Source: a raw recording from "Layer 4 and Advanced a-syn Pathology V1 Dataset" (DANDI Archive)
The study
Alpha-synuclein preformed fibrils, which seed Lewy-like aggregates, were injected into mouse primary visual cortex (V1), and neuronal calcium was imaged there in vivo to follow layer 4 activity 3-6 months later and, in another mouse line, activity at an advanced stage of pathology.

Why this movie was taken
It is one of many recordings in the collection, a spontaneous activity run (spont02) in live Scnn1a-Cre:GCaMP8s mouse 1157, 6 months after injection. The file does not say whether this mouse got fibrils or was a control. Two-photon imaging of GCaMP8s, a calcium indicator targeted mainly to layer 4 excitatory neurons; it brightens when they fire and does not label aggregates. Left: fluorescence at fixed contrast. Right: same field, dF/F above each pixel's 30th percentile in this clip, 0% (black) to +78% (white); fine speckle is noise, embossed edges are tissue motion. Excerpt of raw frames 379-978 of 3000 (10 Hz), 4 averaged per frame: 150 frames, 0.4 s apart, 0-59.6 s, so brief events are blurred. Frames were rigidly aligned (largest shift 9 px), resized and smoothed; bleaching was not corrected. Scale and depth not recorded; the view may be rotated or mirrored. Not chosen for content; may be uneventful.

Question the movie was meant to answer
What spontaneous calcium activity, if any, do the labelled V1 neurons show, where, when, and how is it shared between cells?

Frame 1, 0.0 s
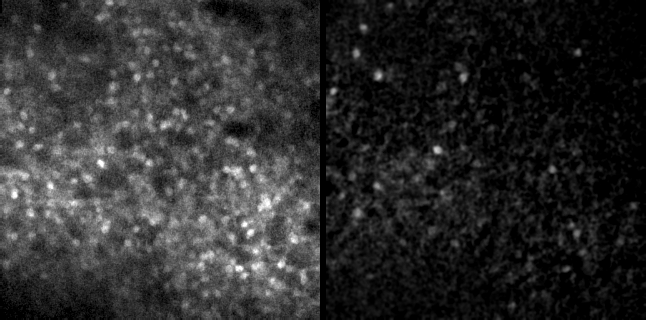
These are layer 4 excitatory neurons in the primary visual cortex of a living mouse, small cells packed so densely that hundreds of GCaMP8s-filled bodies dot the field amid a haze of labelled dendrites, axons and out-of-focus cells. Dark gaps among them are probably blood vessels, which exclude the indicator. From other work, layer 4 is the main target of visual thalamic input, amplifies it through local recurrent excitation and relays it chiefly to layer 2/3. When these cells spike, calcium enters through voltage-gated channels and GCaMP8s brightens, then fades over a few hundred milliseconds or more as calcium is cleared. This run asks what the network does spontaneously. Synuclein pathology could in principle alter synaptic drive or excitability, but aggregates are not labelled and this mouse's treatment is unknown.

At this moment activity is sparse: about a dozen cell-sized spots stand above their own baseline, scattered between many quiet neighbours, so a few neurons are probably firing or still clearing calcium from recent spikes. Several bright resting cells show little dF/F, so brightness alone probably reflects indicator level or focus. A faint, diffuse rise among the cells below the most active one may be neuropil activity, but one frame cannot separate that from noise or drift.

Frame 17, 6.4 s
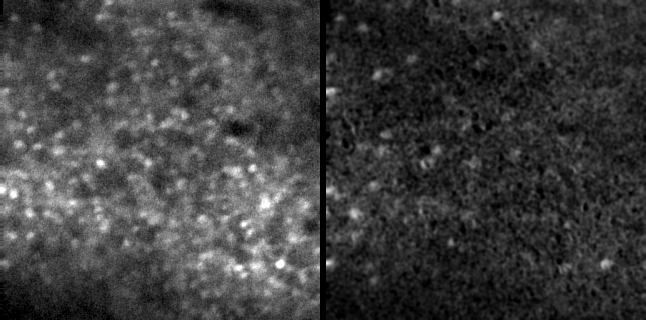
Different small sets of layer 4 neurons take turns firing, with no event recruiting the whole field. By 1.2 s two cells in the densely labelled zone have brightened strongly, with a weak, diffuse rise around them that fades over the next second or two. This is probably local neuropil taking part in a shared burst of input, though motion could contribute. The pair stays bright at 2.0 s, then declines unevenly over about 3 s. That outlasts the usual GCaMP8s decay after a single spike, so these cells probably fired bursts or kept spiking.

By 4.4 s activity is strongest on the opposite side of the field, where one cell flares and is already weaker at 5.2 s. The most active cell of the first frame fades by 2.0 s and brightens again by 4.4 s, so some neurons are re-engaged within seconds.

At 6.4 s tissue movement blurs the cells, so neither their dimming nor the even rise in background is clear evidence of changed firing.

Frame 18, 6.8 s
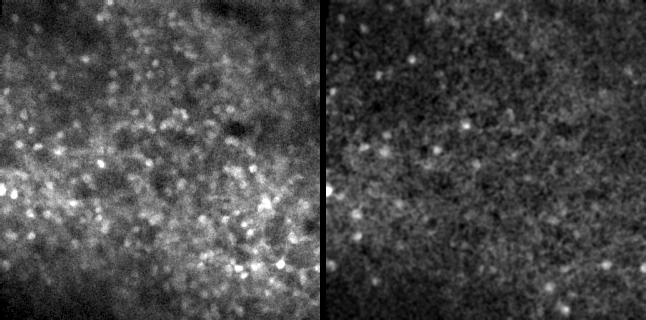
The layer 4 field reaches its highest shared signal so far just after the tissue movement, and a scattered set of neurons rises further above it. The diffuse signal has climbed since about 5.2 s and now stands some 15% above its typical level across nearly the whole field, cell bodies included. The climb began before the blur and peaks in a sharp frame, so shared neuropil or low-level population activity is more likely than motion alone.

With the cells sharp again, one mid-field neuron that did not stand out at 6.4 s is clearly above its surroundings, as is one near the edge of the densely labelled zone, with a weaker cell beside it, and several on the opposite side. A few others, already raised during the blur, remain so, which fits continued firing or slow calcium clearance.

Recovery from blur alone should return a cell only to its usual level, so these local increases probably reflect spiking, although their exact onsets are hidden by the blur. The active cells are spread across the field rather than forming one patch, so the strong drive is selective even while the background is shared. If the animal moved, arousal could have supplied some of it, but behaviour is not recorded here.

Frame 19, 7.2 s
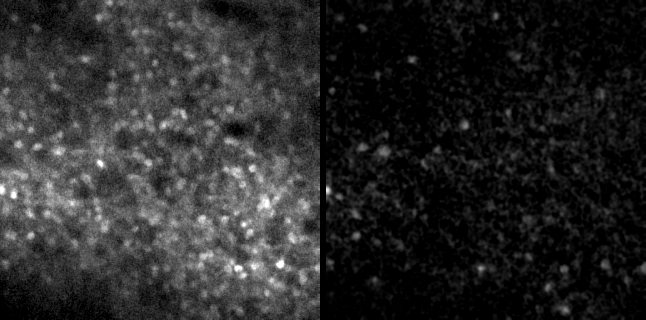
The shared rise subsides within 0.4 s, leaving a small, scattered set of layer 4 neurons with raised calcium. The diffuse signal between cells falls across nearly the whole field, including areas with no distinct cell bodies, and cell bodies fall by a similar fraction. The cells were already sharp at the peak and their resting mosaic does not change as the signal drops, so tissue settling back into focus explains little of it. Calcium clearing as shared input eases fits better, and GCaMP8s can clear this fast, although nothing here rules out a change in light delivery or collection.

The active neurons do not all follow this drop equally. The mid-field cell and the neighbouring pair to one side of it still stand clear of their surroundings, which suggests slow clearance or continued spiking. Another mid-field cell fades much further, so its burst has probably ended. Two cells in the lower part of the field now stand out weakly, perhaps newly firing.

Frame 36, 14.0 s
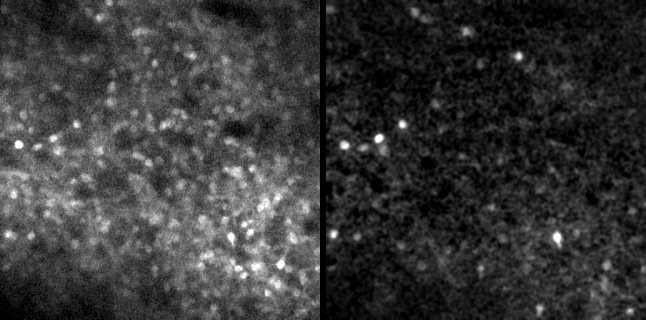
The layer 4 population quiets further, then a small, widely spaced set of neurons builds up calcium together and holds it. At 8.4 s almost nothing stands above baseline, so the decline at 7.2 s was not complete. By 9.2 s a teardrop-shaped neuron in the densely labelled zone has risen, its tapering end probably the base of a dendrite. It is strong by 11.6 s, along with three cells in a loose row on the opposite side, one at the field's edge and a weaker one farther off. The row's cells climb between about 9.6 and 11 s, the most intense almost doubling from 10.4 to 10.8 s. Most are still raised at 14.0 s.

If this is firing, such a plateau needs repeated spiking, perhaps from shared recurrent or thalamic drive. A slow depth shift could explain part of it, because a bright resting cell near the row dims progressively from about 10.4 s while the row stays bright. Yet nearly all the other resting cells keep their usual contrast, so a field-wide shift cannot account for most of the rise. The diffuse rise by 14.0 s may be neuropil calcium or a small change in focus.

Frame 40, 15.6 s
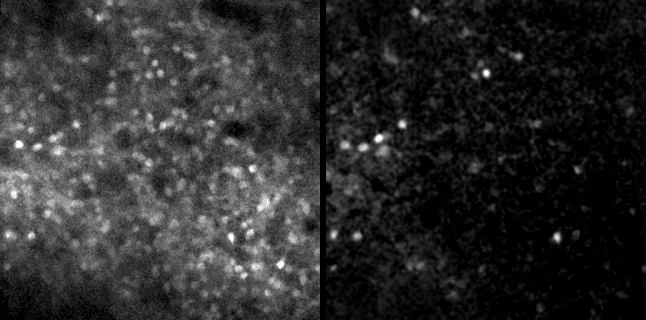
The layer 4 population exchanges active members again while the loose row of neurons holds its raised calcium for at least another 1.6 s. One cell in that row strengthens, so its members do not simply decay together. The teardrop neuron stays strong until 14.4 s, then weakens, and its tapering end fades before the body. Thin dendrites clear calcium faster than cell bodies, so this fits the end of a burst, although a small depth change could also hide the process.

Between 14.4 and 14.8 s a neuron in the upper field rises sharply and stays high, with a weaker neighbour beside it, while a previously bright cell nearby fades. This could be a handover of firing, but several cells around them also come into view or dim together, which leaves a focus shift plausible.

The diffuse signal falls most in the densely labelled zone by 15.2 s and persists faintly on the opposite side. Neuropil activity may have subsided regionally, or the tissue may have tilted slightly.

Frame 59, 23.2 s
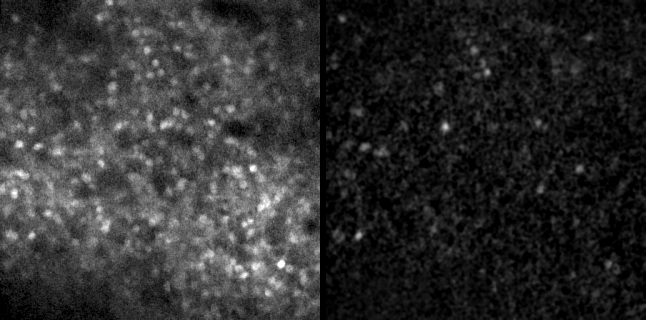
The sustained episode in this layer 4 network winds down over several seconds, cell by cell, while a few other neurons take their turn. In the loose row, two members strengthen by 16.8 s as the previously strongest one weakens. That one has largely faded by 20.8 s, yet a broader cell just below the row is then more prominent. By 23.2 s only weak signal remains there. These staggered time courses favour separate spike trains over one shared depth shift, though slow refocusing may still contribute.

The upper-field neuron stays high until about 20.8 s, probably through repeated spiking, and a neighbour joins it around 19-21 s before both fade. The teardrop neuron has largely faded by 16.8 s, when a cell in the densely labelled zone has risen. A bright neuron deeper in that zone is raised from about 19 to 22 s. On the opposite side, the cell that flared at 4.4 s fires strongly again, peaking near 21.6 s. By 22.0 s a new mid-field cell has come on and is still raised at 23.2 s.

A field-wide diffuse rise at 16.8 s is gone by 18.0 s. The tissue does not visibly move and the cells stay sharp, so a swing in neuropil activity is more likely than focus.

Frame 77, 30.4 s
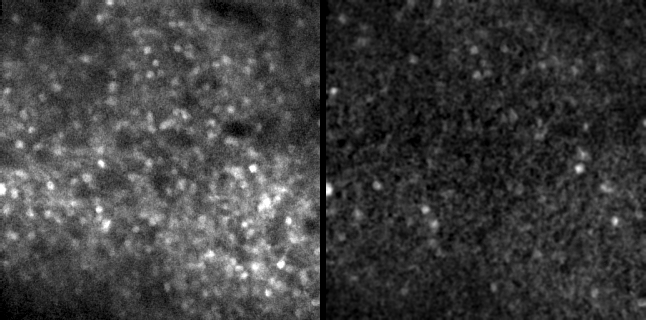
Activity in this layer 4 network passes abruptly to one local group and then to other neurons over about 7 s. At 23.6 s, within a single 0.4 s step, several closely spaced upper-field neurons brighten strongly or strengthen together, and a neuron beside the dark, probably vascular gap jumps with them. The diffuse signal then collapses by 24.4 s while the group stays clear and the mid-field cell raised at 23.2 s is largely spent. The group remains high at 25.6 s as the background returns, so its rise does not follow the background and probably reflects firing. So tight a shared onset suggests common thalamic or local recurrent input. The cell beside the gap loses half its response within 0.8 s, so it fired more briefly. The others decline unevenly: two adjacent cells outlast the rest to 29.2 s, then fade, which suggests repeated spiking.

By 28.0 s a neuron in the densely labelled zone has come on, and it stays raised. On the opposite side, one cell rises by 29.2 s and its neighbour by 30.4 s. Another at the field's edge becomes very bright, although drift may have brought more of it into view. The broad diffuse rise at 30.4 s is probably neuropil activity, though a focus change cannot be excluded.

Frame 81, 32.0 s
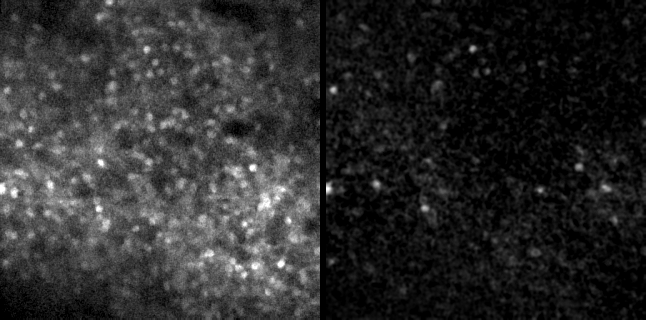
Neurons in the densely labelled zone fire on separate schedules rather than as one burst. The bright neuron deep in the zone, the one raised near 19-22 s, is modestly up at 30.4-31.2 s and back near baseline by 32.0 s, a brief response that fits a few spikes. The teardrop neuron, a different cell, stays silent. Meanwhile a cell on the upper side of the zone strengthens until 31.2 s and then declines, while another beside the zone fades steadily from 30.8 s. A small neuron between the zone and mid-field comes on at 31.6 s and is clearer by 32.0 s.

On the opposite side, one of two adjacent cells fades by 30.8 s while its partner stays raised, so even close neighbours do not share all their drive. One upper-field cell also re-engages by 31.6 s.

The diffuse signal drops sharply at 32.0 s, most on the upper and densely labelled sides. Falling neuropil calcium is the likelier cause, though slight motion at 31.6 s may exaggerate the final dimming of some cells.

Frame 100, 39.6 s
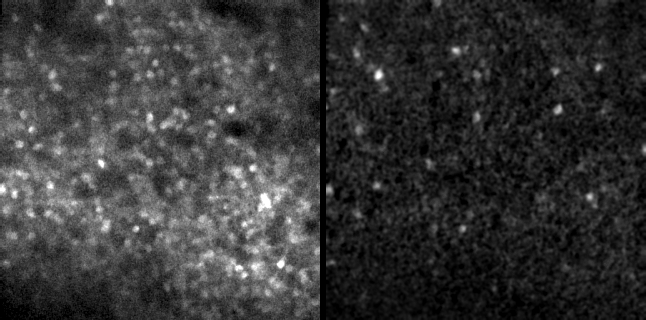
The layer 4 network drops into a lull about as deep as the one near 8-9 s, then restarts through small groups that replace one another within a second or two. At 33.2 s even cells raised at 32.0 s nearly vanish along with the diffuse signal, which falls about 14% below its typical level. The resting cells keep their places and contrast, so a lull in shared input is more likely than a focus shift.

A neuron at the field's edge, opposite the densely labelled zone, is strongly raised at 34.4 and 36.0 s and fades by 38.4 s, probably after a burst. Two touching mid-field cells and a few neighbours brighten together at 36.0 s, then largely fade by 37.2 s, which suggests brief, shared local input. A pair above them outlasts them, declining slowly after 37.2 s.

One upper-field neuron on the edge cell's side appears by 38.4 s and strengthens by 39.6 s, when a cell beside the dark, probably vascular gap and other scattered neurons are also raised. These separate cells rise above the even diffuse increase, so selective firing is likely.

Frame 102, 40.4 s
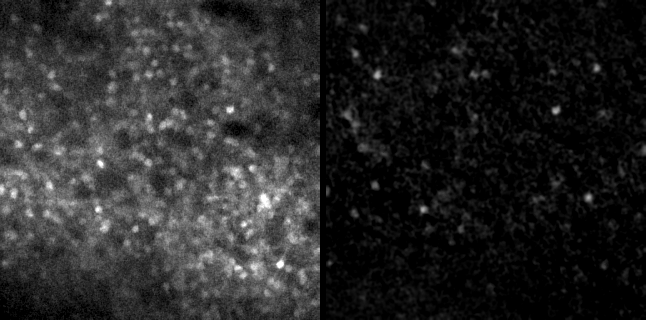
The layer 4 network settles back to sparse firing within 0.4 s, while one neuron and one small patch of tissue move the other way. The diffuse signal falls almost everywhere by 40.0 s and stays low, so neuropil input may have eased, though refocusing would look similar.

The upper-field neuron that was strengthening at 39.6 s declines, another near the top of the field fades faster, and a mid-field cell is nearly gone by 40.4 s, so their bursts have probably ended. The cell beside the vascular gap and one in the densely labelled zone stay distinct, which fits continued spiking or slow clearance.

Against this fall, a neuron below mid-field comes on faintly at 40.0 s and is clear by 40.4 s, so it has probably just fired. Toward the edge opposite the dense zone, a ragged patch broader than one cell body becomes more distinct. It may be dendrites and slightly out-of-focus cells sharing local input, but its irregular outline leaves local tissue shift possible.

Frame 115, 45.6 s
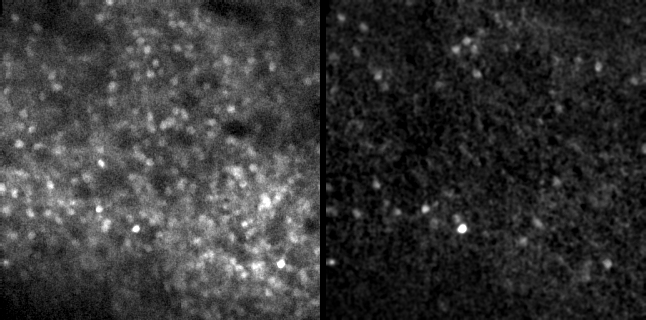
One layer 4 neuron below mid-field becomes the strongest responder, while the cells that led earlier fall away. It is only weakly raised from 42.0 to 44.0 s, jumps by 44.8 s and climbs further by 45.6 s. Most cells around it barely change, so a growing burst of spikes explains this better than refocusing. The neuron beside it, which came on at 40.4 s, fades and then strengthens again by 45.6 s, perhaps sharing some drive.

The cell beside the vascular gap peaks near 41.2 s and declines over about 3 s, consistent with a burst ending. The ragged patch breaks into separate spots by 41.2 s and then fades, so it probably included several cells. The bright neuron deep in the densely labelled zone re-engages by 44.8 s and is slightly weaker at 45.6 s, while the teardrop neuron stays quiet.

A small upper-field cluster emerges from 44.0 s, even though the diffuse signal is then at a low, which favours locally shared firing. The diffuse signal itself rises and falls twice without visible movement, so neuropil activity is more likely than focus.

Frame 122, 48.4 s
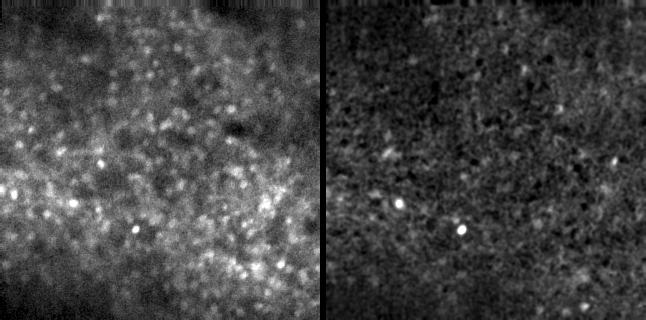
The strongest layer 4 neuron, below mid-field, stays near the top of the dF/F scale from 45.6 to 48.4 s while the network around it quiets. It remains bright as diffuse signal nearly vanishes by 47.6 s, so repeated spiking is more likely than shared background change. Its neighbour declines from about 46.4 s and is barely distinct by 48.0 s, so any drive they shared did not hold both cells active. The upper-field cluster also fades by 47.6 s, probably as its burst ends.

During this lull, a few widely separated cells emerge: one in the upper field, one near the lower edge and one at the far side, all clear by 48.0 s. Their rise against a low background favours selective firing.

At 48.4 s another neuron beyond the fading neighbour brightens abruptly. It may have begun a burst, but the tissue moves in the same frame and several cells change focus, so its onset and the renewed diffuse rise remain uncertain.

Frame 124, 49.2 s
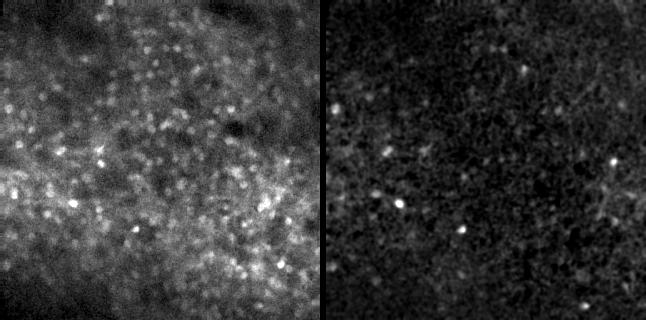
The layer 4 neuron that brightened abruptly at 48.4 s keeps its calcium high through the tissue movement and after the cells sharpen again, so its rise was probably a real burst rather than a focus change. The previously dominant neuron below mid-field moves the other way: it weakens at 48.8 s and again by 49.2 s, though still clearly raised. After nearly 4 s near the top of the scale, its spiking has probably slowed or stopped, leaving calcium to clear, although some refocusing may contribute.

A neuron at the field's edge, opposite the densely labelled zone, appears by 48.8 s and strengthens by 49.2 s. The far-side cell is obscured during the blur, then stands out more strongly than before. Both do so while diffuse signal falls across nearly the whole field, which favours selective firing, but depth change could exaggerate them. That broad fall follows the end of the movement, so the rise at 48.4 s is weak evidence of shared neuropil input.

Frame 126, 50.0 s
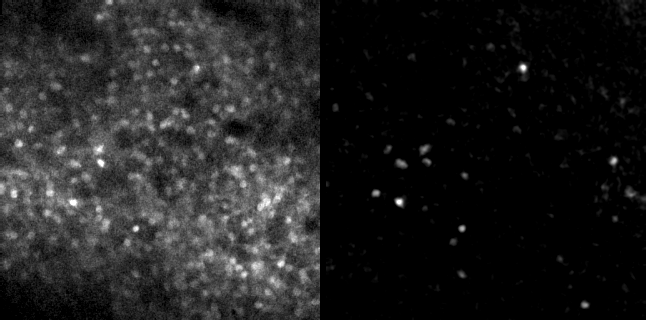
The layer 4 network falls into another lull, yet a few neurons increase their calcium as diffuse signal drops below baseline almost everywhere. An upper-field cell, weak at 49.2 s, climbs in two steps to become one of the strongest by 50.0 s while most cells around it stay quiet, so it is probably firing a growing burst. On the edge cell's side of the field, three closely spaced neurons come up at 49.6 s and remain distinct at 50.0 s, as an adjacent one dims. They may share some local drive, but several cell bodies also sharpen here, so a depth change could account for these modest rises.

The edge neuron fades almost completely within 0.8 s, fitting a brief burst. The previously dominant neuron below mid-field keeps declining, consistent with calcium clearance, whereas the cell that brightened at 48.4 s stays high, probably still spiking. The broad diffuse drop could be falling neuropil calcium or refocusing.

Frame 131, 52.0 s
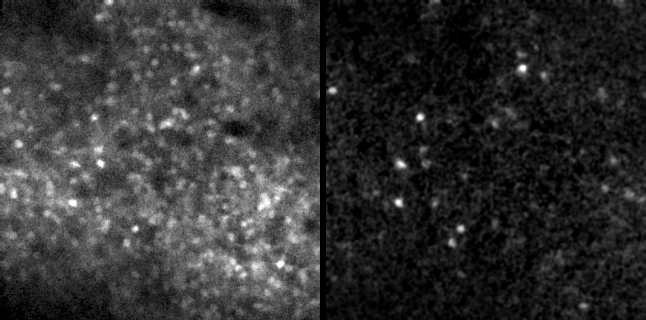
The layer 4 network leaves its lull through staggered recruitment of a few neurons on the side opposite the densely labelled zone. One of the three closely spaced cells noted at 50.0 s strengthens sharply by 51.2 s while the others stay weak, so they do not all share the same drive. A neuron above them is barely visible at 50.8 s, then climbs to become one of the strongest by 51.6 s, and another at that edge of the field follows by 52.0 s. The first two rise before most of the diffuse increase, which makes selective firing likely.

The upper-field cell and the one that brightened at 48.4 s stay high, probably through continued spiking, whereas the far-side neuron fades steadily to 51.6 s, fitting calcium clearance.

Diffuse signal then rises across the whole field at 52.0 s, with no clear displacement or blurring of the tissue. Shared neuropil input is therefore probably returning, and it may also account for the modest brightening of the formerly dominant neuron and its neighbour.

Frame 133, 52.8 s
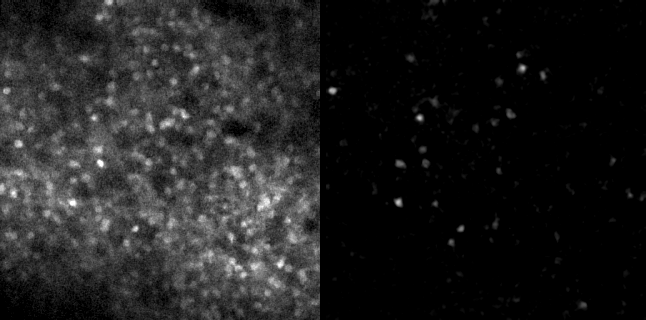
The recently recruited layer 4 neurons begin to drop out at different rates as diffuse signal falls to near baseline everywhere. The neuron that led the three closely spaced cells loses much of its signal by 52.4 s and is weak by 52.8 s, so its burst has probably ended. One of its partners barely changes, further evidence that they do not share all their drive. The neuron above them also declines, whereas the cell at the field's edge stays high, as expected if its later burst is still under way.

The upper-field cell and the one that brightened at 48.4 s hold through 52.4 s, then weaken, so their spiking may be slowing. A mid-field cell becomes more distinct against the falling background, so it may be newly firing.

The diffuse rise at 52.0 s reverses within about 0.8 s while the tissue stays in place and equally sharp. A brief pulse of shared neuropil activity fits this better than motion, and the falling background accounts for only part of the bright cells' dimming, because they also lose signal relative to their surroundings.

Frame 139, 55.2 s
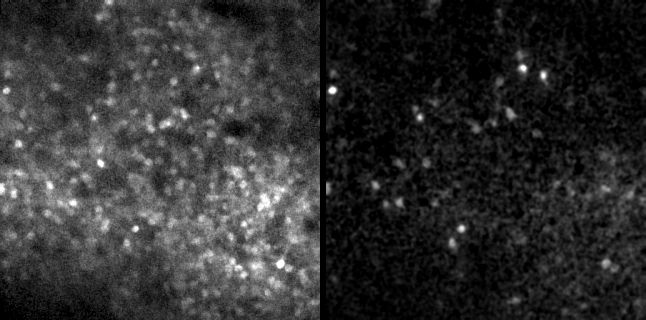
The layer 4 network re-engages in local groups. Beside the upper-field cell, a previously weak neuron brightens by 53.6 s and is strong by 54.0 s. The upper-field cell recovers by 54.4 s and both are bright at 55.2 s, so its earlier weakening was a pause rather than the end of its activity. Their offset timing suggests overlapping drive but separate spike trains.

In the densely labelled zone, the bright neuron deep in the zone re-engages. A thin process reaching from it toward mid-field, probably a dendrite, becomes distinct at 53.6 s, before the body peaks near 54.8-55.2 s, when an adjacent cell joins it. Calcium may change sooner in the thin dendrite, although a small depth shift could also expose it. Diffuse signal builds unevenly, strongest in this zone by 55.2 s, which suggests regional neuropil activity or tilt.

The edge cell stays high, probably through continued spiking, while a neuron lower on its side fades and two small neighbours emerge by 54.8 s.

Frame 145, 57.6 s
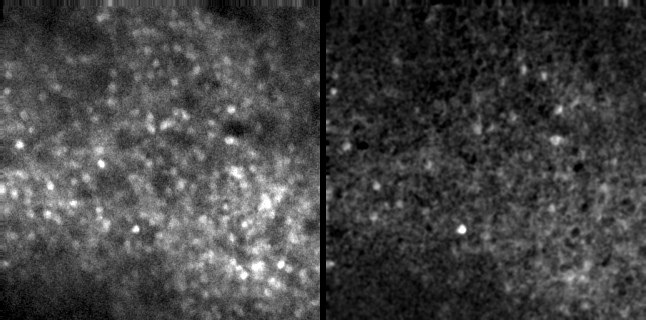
Most of the recently active layer 4 neurons drop out over about 2 s, while one below mid-field re-engages. The upper-field pair stays bright through 56.0 s, as diffuse signal nearly disappears, then declines and is weak by 57.6 s. The edge cell holds until 56.8 s before falling. The bright neuron deep in the densely labelled zone holds to 56.4 s and fades by 57.2 s, its partner earlier, as do several small cells on the opposite side. These staggered declines fit separate bursts ending and calcium clearing.

The neuron below mid-field that dominated near 46 s weakens until 56.0 s, begins to recover at 56.4 s and is clearly stronger by 56.8 s, staying high while its neighbour fades. It gains on its surroundings and its rise precedes the largest diffuse increase, so renewed spiking is likely, and again the two do not share all their drive.

At 57.6 s two neurons flanking the vascular gap emerge and diffuse signal rises, most in the densely labelled zone. The tissue shifts in the same frame, so new firing, neuropil input and focus change cannot be separated yet.

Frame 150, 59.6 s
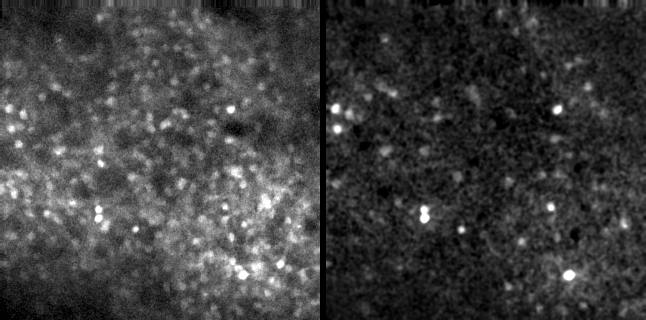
The layer 4 network ends the clip with strong, staggered recruitment of a few widely separated neurons. One deep in the densely labelled zone appears by 58.0 s, climbs steeply to 58.8 s and stays near the top of the scale, probably firing a sustained burst. The diffuse halo around it peaks and then shrinks while the cell stays high, fitting brief local neuropil activity or refocusing. On the opposite side, two edge neurons rise one after the other, and two touching cells build until both are intense at 59.6 s. These cells stay bright once the tissue sharpens and background falls, so motion alone is unlikely to explain them. Movement accompanies the recruitment, so arousal is a possible shared drive.

Of the two cells beside the vascular gap, one strengthens and the other fades, so only the first clearly fired a lasting burst. The neuron below mid-field also declines. Across the minute, activity was sparse and rotating, with small, partly overlapping groups and no clear population-wide burst.

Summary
Layer 4 excitatory neurons amplify thalamic input through recurrent excitation, and GCaMP8s reports their spiking as calcium rises. Over this minute, firing was sparse: small sets of cells took turns while most neighbours stayed near baseline. Among the 90 most responsive cells, typically 7 and at most 16 stood over 30% above their surroundings at once. Two cells in the densely labelled zone rose together by 1.2-2.0 s. A loose row of neurons held raised calcium from about 10 to 20 s; a bright resting cell nearby dimmed over the same period, but nearly all others kept their contrast, so a depth shift probably explains only part of that episode. An upper-field group and a neuron beside the vascular gap switched on within one 0.4 s step at 23.6 s, and two of the group stayed raised to about 29 s. A near-silent lull at 33 s preceded brief mid-field recruitment at 36.0 s. One neuron below mid-field dominated at 45.6-48.4 s, probably through repeated spiking, and strengthened again at 56.8 s. Widely separated neurons ended the clip with intense signals at 58-59.6 s.

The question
Partly answered. The labelled neurons show clear spontaneous calcium activity: scattered cells, brief responses or plateaus of several seconds, and repeated engagement. Strong responses are shared only within small, partly overlapping groups, and partners often start or stop separately. The best evidence is 45.6-48.4 s and 50.0 s, when single cells stay high against a low background, with 23.6-25.6 s for a local group. A weaker signal is shared by the whole field, swinging about 15% either way. Swings at 48.4 and 57.6-59.6 s accompany clear movement, but many others, including the falls at 7-8, 24 and 33 s and the pulse at 52.0 s, occur with cells sharp and in place, so shared neuropil activity is their likeliest source. Spike counts, fast synchrony and any effect of synuclein pathology cannot be judged.

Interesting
1. The neuron beside the vascular gap and one below mid-field are both raised at 40.4 s and again at 59.6 s, the second time with a touching partner. They could belong to a recurring ensemble. Confidence is low: the first fired without the second at 23.6 s, and the second without the first at 29-32 and 45-48 s. Pairwise correlations across all 3000 frames, tested against time-shifted traces, would tell.

2. The field-wide swings may be population activity in neuropil. In mouse V1 layer 2/3, neuropil fluctuations are coherent over at least 200 µm and depend on brain state (PMC5519560). Confidence is moderate: labelled tissue and cells change by similar fractions while the resting mosaic holds, but illumination or light collection could do the same. Recordings from other mice in this collection show swings of similar size, so they are no sign of pathology by themselves. Local field potential recording with a calcium-independent red marker would separate these.

3. Strong, scattered recruitment accompanies the clip's largest tissue movement at 58-59.6 s, perhaps because arousal selectively engages some neurons. Confidence is low to moderate: the bright cells outlast the blur, but behaviour is unknown, and excitatory V1 neurons were largely unresponsive to running in darkness in other work (PMC5030095). Recording running and pupil size, with a red marker to track focus, and comparing fibril-injected with control mice would test this.

